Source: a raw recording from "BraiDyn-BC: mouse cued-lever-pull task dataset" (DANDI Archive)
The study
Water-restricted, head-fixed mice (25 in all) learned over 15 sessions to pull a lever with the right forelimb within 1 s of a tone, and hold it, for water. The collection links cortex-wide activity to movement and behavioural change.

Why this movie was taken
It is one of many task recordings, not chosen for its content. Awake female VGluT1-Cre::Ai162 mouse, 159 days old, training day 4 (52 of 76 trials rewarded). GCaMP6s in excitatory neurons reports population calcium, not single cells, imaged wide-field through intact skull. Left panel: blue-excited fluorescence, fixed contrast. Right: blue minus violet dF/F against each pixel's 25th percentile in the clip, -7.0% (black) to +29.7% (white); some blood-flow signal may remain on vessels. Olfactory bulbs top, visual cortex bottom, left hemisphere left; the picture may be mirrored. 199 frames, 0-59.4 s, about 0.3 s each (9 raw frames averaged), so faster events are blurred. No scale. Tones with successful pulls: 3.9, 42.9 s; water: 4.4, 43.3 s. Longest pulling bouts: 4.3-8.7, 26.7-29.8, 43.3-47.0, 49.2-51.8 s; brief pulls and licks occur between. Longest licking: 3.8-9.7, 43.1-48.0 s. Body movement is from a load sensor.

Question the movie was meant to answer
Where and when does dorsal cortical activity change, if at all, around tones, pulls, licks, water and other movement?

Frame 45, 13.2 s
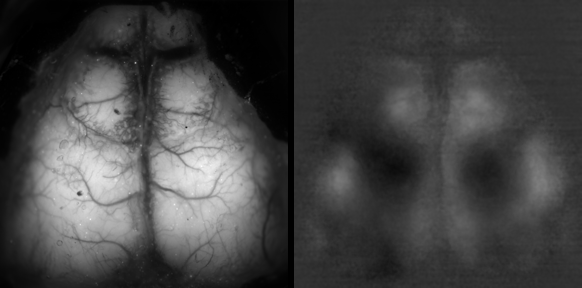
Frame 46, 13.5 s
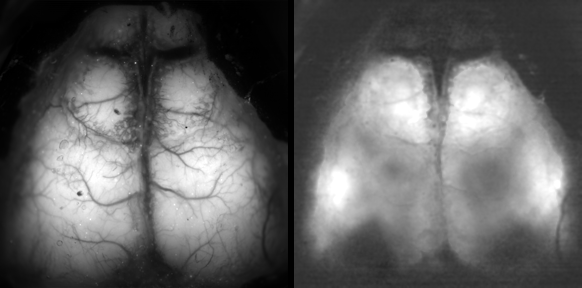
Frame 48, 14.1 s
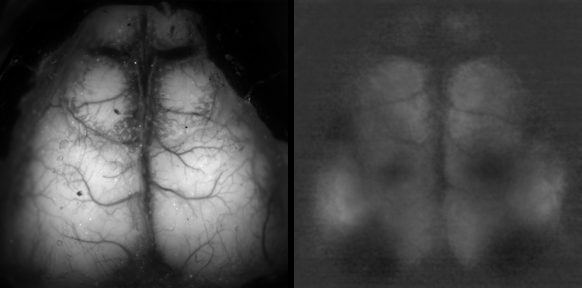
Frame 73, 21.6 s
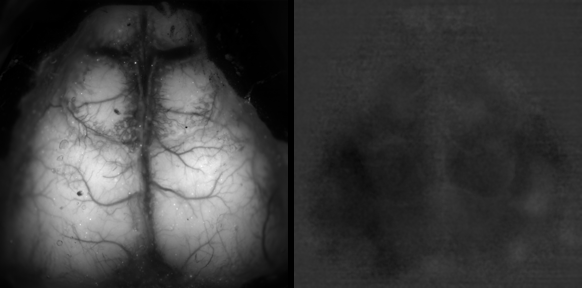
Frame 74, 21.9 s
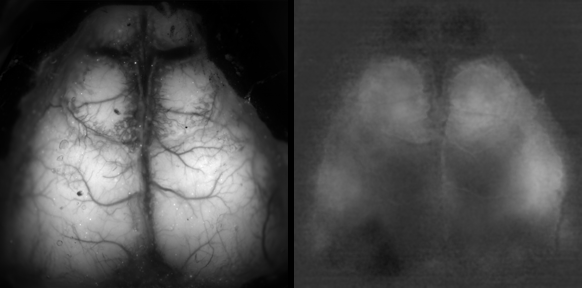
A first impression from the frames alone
The clip ends in nearly the same map that came just before the first burst, which makes a testable prediction. Seen: at 59.4 s paired lateral foci, paired medial frontal foci and paired round parietal silences match the map at 13.2 s, one sample before the first large burst and 0.6 s before a short pull. Limb silence with lateral activity is also present at 3.3 s, before the first tone and pull, and at 11.1 s, just before a lick and pull. Right limb silence with lateral foci precedes the 35.7 s burst. Inference: still limbs with raised whisker and frontal activity may be a preparatory state from which movement or a burst is launched. The final state is slower and longer than the 13.2 s one, so it could instead be ordinary quiet whisking.

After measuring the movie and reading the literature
Between-movement brain map often precedes next movement
When these four mice stop pulling and licking, limb areas of cortex go quiet relative to side and frontal areas, and this map usually builds until the next movement, but it mostly tracks how long the animal has been still, so whether it forecasts movement is unproven.

The check the reader asked for, projecting the map over the whole session and matching quiet periods, could not be run: only one-minute clips were available, and nothing after 59.4 s. What follows is a smaller version in six clips from four mice.

The observation is right. At 13.2 and 59.4 s the limb patches lie 2-5% below baseline, lateral foci 8-16% and frontal foci 7-9% above, and the two maps correlate at 0.67, or 0.75 with the clip mean removed. But 10.8-11.4 s is a closer match to the end, and the 13.2 s frame may hold the start of the burst.

The map is not special to these moments. In 6 of 6 clips its index is low just after a bout and higher after 1.5-2.5 s of stillness. The limb fall is general; a late rise of lateral and frontal signal above the clip mean appears only in the mouse of this clip.

Does it foretell movement? Time since the last bout separates upcoming bouts nearly as well as the map (AUC 0.66 against 0.70). With elapsed time matched, all six AUCs exceed 0.5 (0.59-0.75), and together the five other clips give p=0.014, but the three other mice alone give 0.099. Counting episodes strictly, 30 of 46 are followed by a bout within 0.9 s against 22.4 expected. Nearly all of the excess is in mouse #122 (19 of 22 against 12.6); elsewhere it is 11 of 24 against 9.7. Only 45 of 90 bouts had a high index in the preceding 0.9 s, so the map is not required. Early paw or nose movement, which the source reports in one session, could give the same result.

Bursts are not forecast: five in the clip where the idea arose favour it, but three other clips give AUC 0.58, 0.47 and 0.43.

Processing matters. Averaging nine raw frames can mix a burst or lick onset into the frame before it, as perhaps at 13.2 s and at 11.1 s. The percentile baseline sets what counts as dark, and calcium decay can prolong limb signal after a bout. None of these would create paired bright lateral and frontal foci lasting 1.5 s, as at the end.

I conclude that this is a between-movement state. Its cause is untested; whisking is inferred from position. The nearest paper opened, PMC9671502, already reports motor cortex inhibition and decodable activity seconds before self-started pulls. What remains is the particular map, and a possible forecast in one mouse.

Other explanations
1) Weak preparatory component beyond elapsed time (about 25%; can coexist). For: elapsed-matched AUCs for a bout within 0.9 s are 0.66, 0.75, 0.64, 0.59, 0.70, 0.60, all above 0.5; Fisher p 0.006, or 0.014 without main; stable to ROI jitter of 8 px (0.004-0.016). Against: no single clip is convincing; the three other mice alone give p 0.099; at 0.3 s the mean is only 0.60; dropping frames at or after a >3% global rise gives p 0.03 (0.9 s) and 0.08 (0.6 s); lateral alone p 0.70, frontal 0.12, limb 0.12. Strict episodes (bout must start after the threshold frame): 30 of 46 followed within 0.9 s against 22.4 expected from elapsed time, but the excess is in mouse #122 (19 of 22 against 12.6); the others give 11 of 24 against 9.7.
2) Early, unsensed movement (about 40%; coexists). For: the source reports forepaws and nose moving before pull onset in one session. Against: limb patches are dim.
3) Bursts launched from the map (about 10%). For: main AUC 0.83, n=5, where it was noticed. Against: 0.58, 0.47, 0.43 (n=15, 9, 2) elsewhere.
4) Calcium decay and baseline choice making limbs look dark (partly true, about 35%). Decay cannot lift lateral and frontal foci.
5) Residual blood flow or drift (under 5%): paired areal shapes and fast resets argue against; I could not rerun the correction.

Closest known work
Nearest: PMC9671502 (opened, passages): self-initiated lever pulls, mouse wide-field calcium. Same: stereotyped change in motor and limb cortex before pulls, motor cortex inhibition from about 5 s before, reduced body movement, pulls decoded seconds ahead. Differs: many sessions, long lockouts, no tone; the passages read do not describe limb silence with lateral and medial frontal foci. Left as new: that particular map and its reset at each bout, in six one-minute clips.
PMC12307678 (opened): same data, pull-aligned maps; no such analysis in the passages read.
PMC12871110 (opened, passages): cortex-movement correlation and motifs before spontaneous movements; different question.
PMC8285666 (opened, passages): orofacial cortex deactivation with whisker secondary motor activation while licking is withheld; cue-evoked, different body part.
PMC10120783 (abstract only): secondary motor cortex in spontaneous locomotion transitions.
PMC10860602 (abstract only): inputs to barrel cortex in whisking; bears on the whisking label only in general.

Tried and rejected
Could not be run: the seconds after the clip, whole-session template projection, whisker or paw video. Raw prediction looked strong in mouse #122 (shift p below 0.001 at 0.9 s) but elapsed time explains about as much. Index in the last full frame before a bout exceeds shifted data in 5 of 6 clips, not in 899 (p 0.367). Lenient episode count, 51 of 62 against about 29 from time shifts, does not match elapsed time and counts bouts that began during an episode; the strict count replaces it. Global signal does not predict (p 0.73). Several signals and three horizons were tried and p values are uncorrected. Automatic registration to the other mice failed (error 0.85-0.91): their ROIs were placed by hand. Main ROIs came from frame 199, so main is not independent. The main brain mask was used for global signal in every clip.

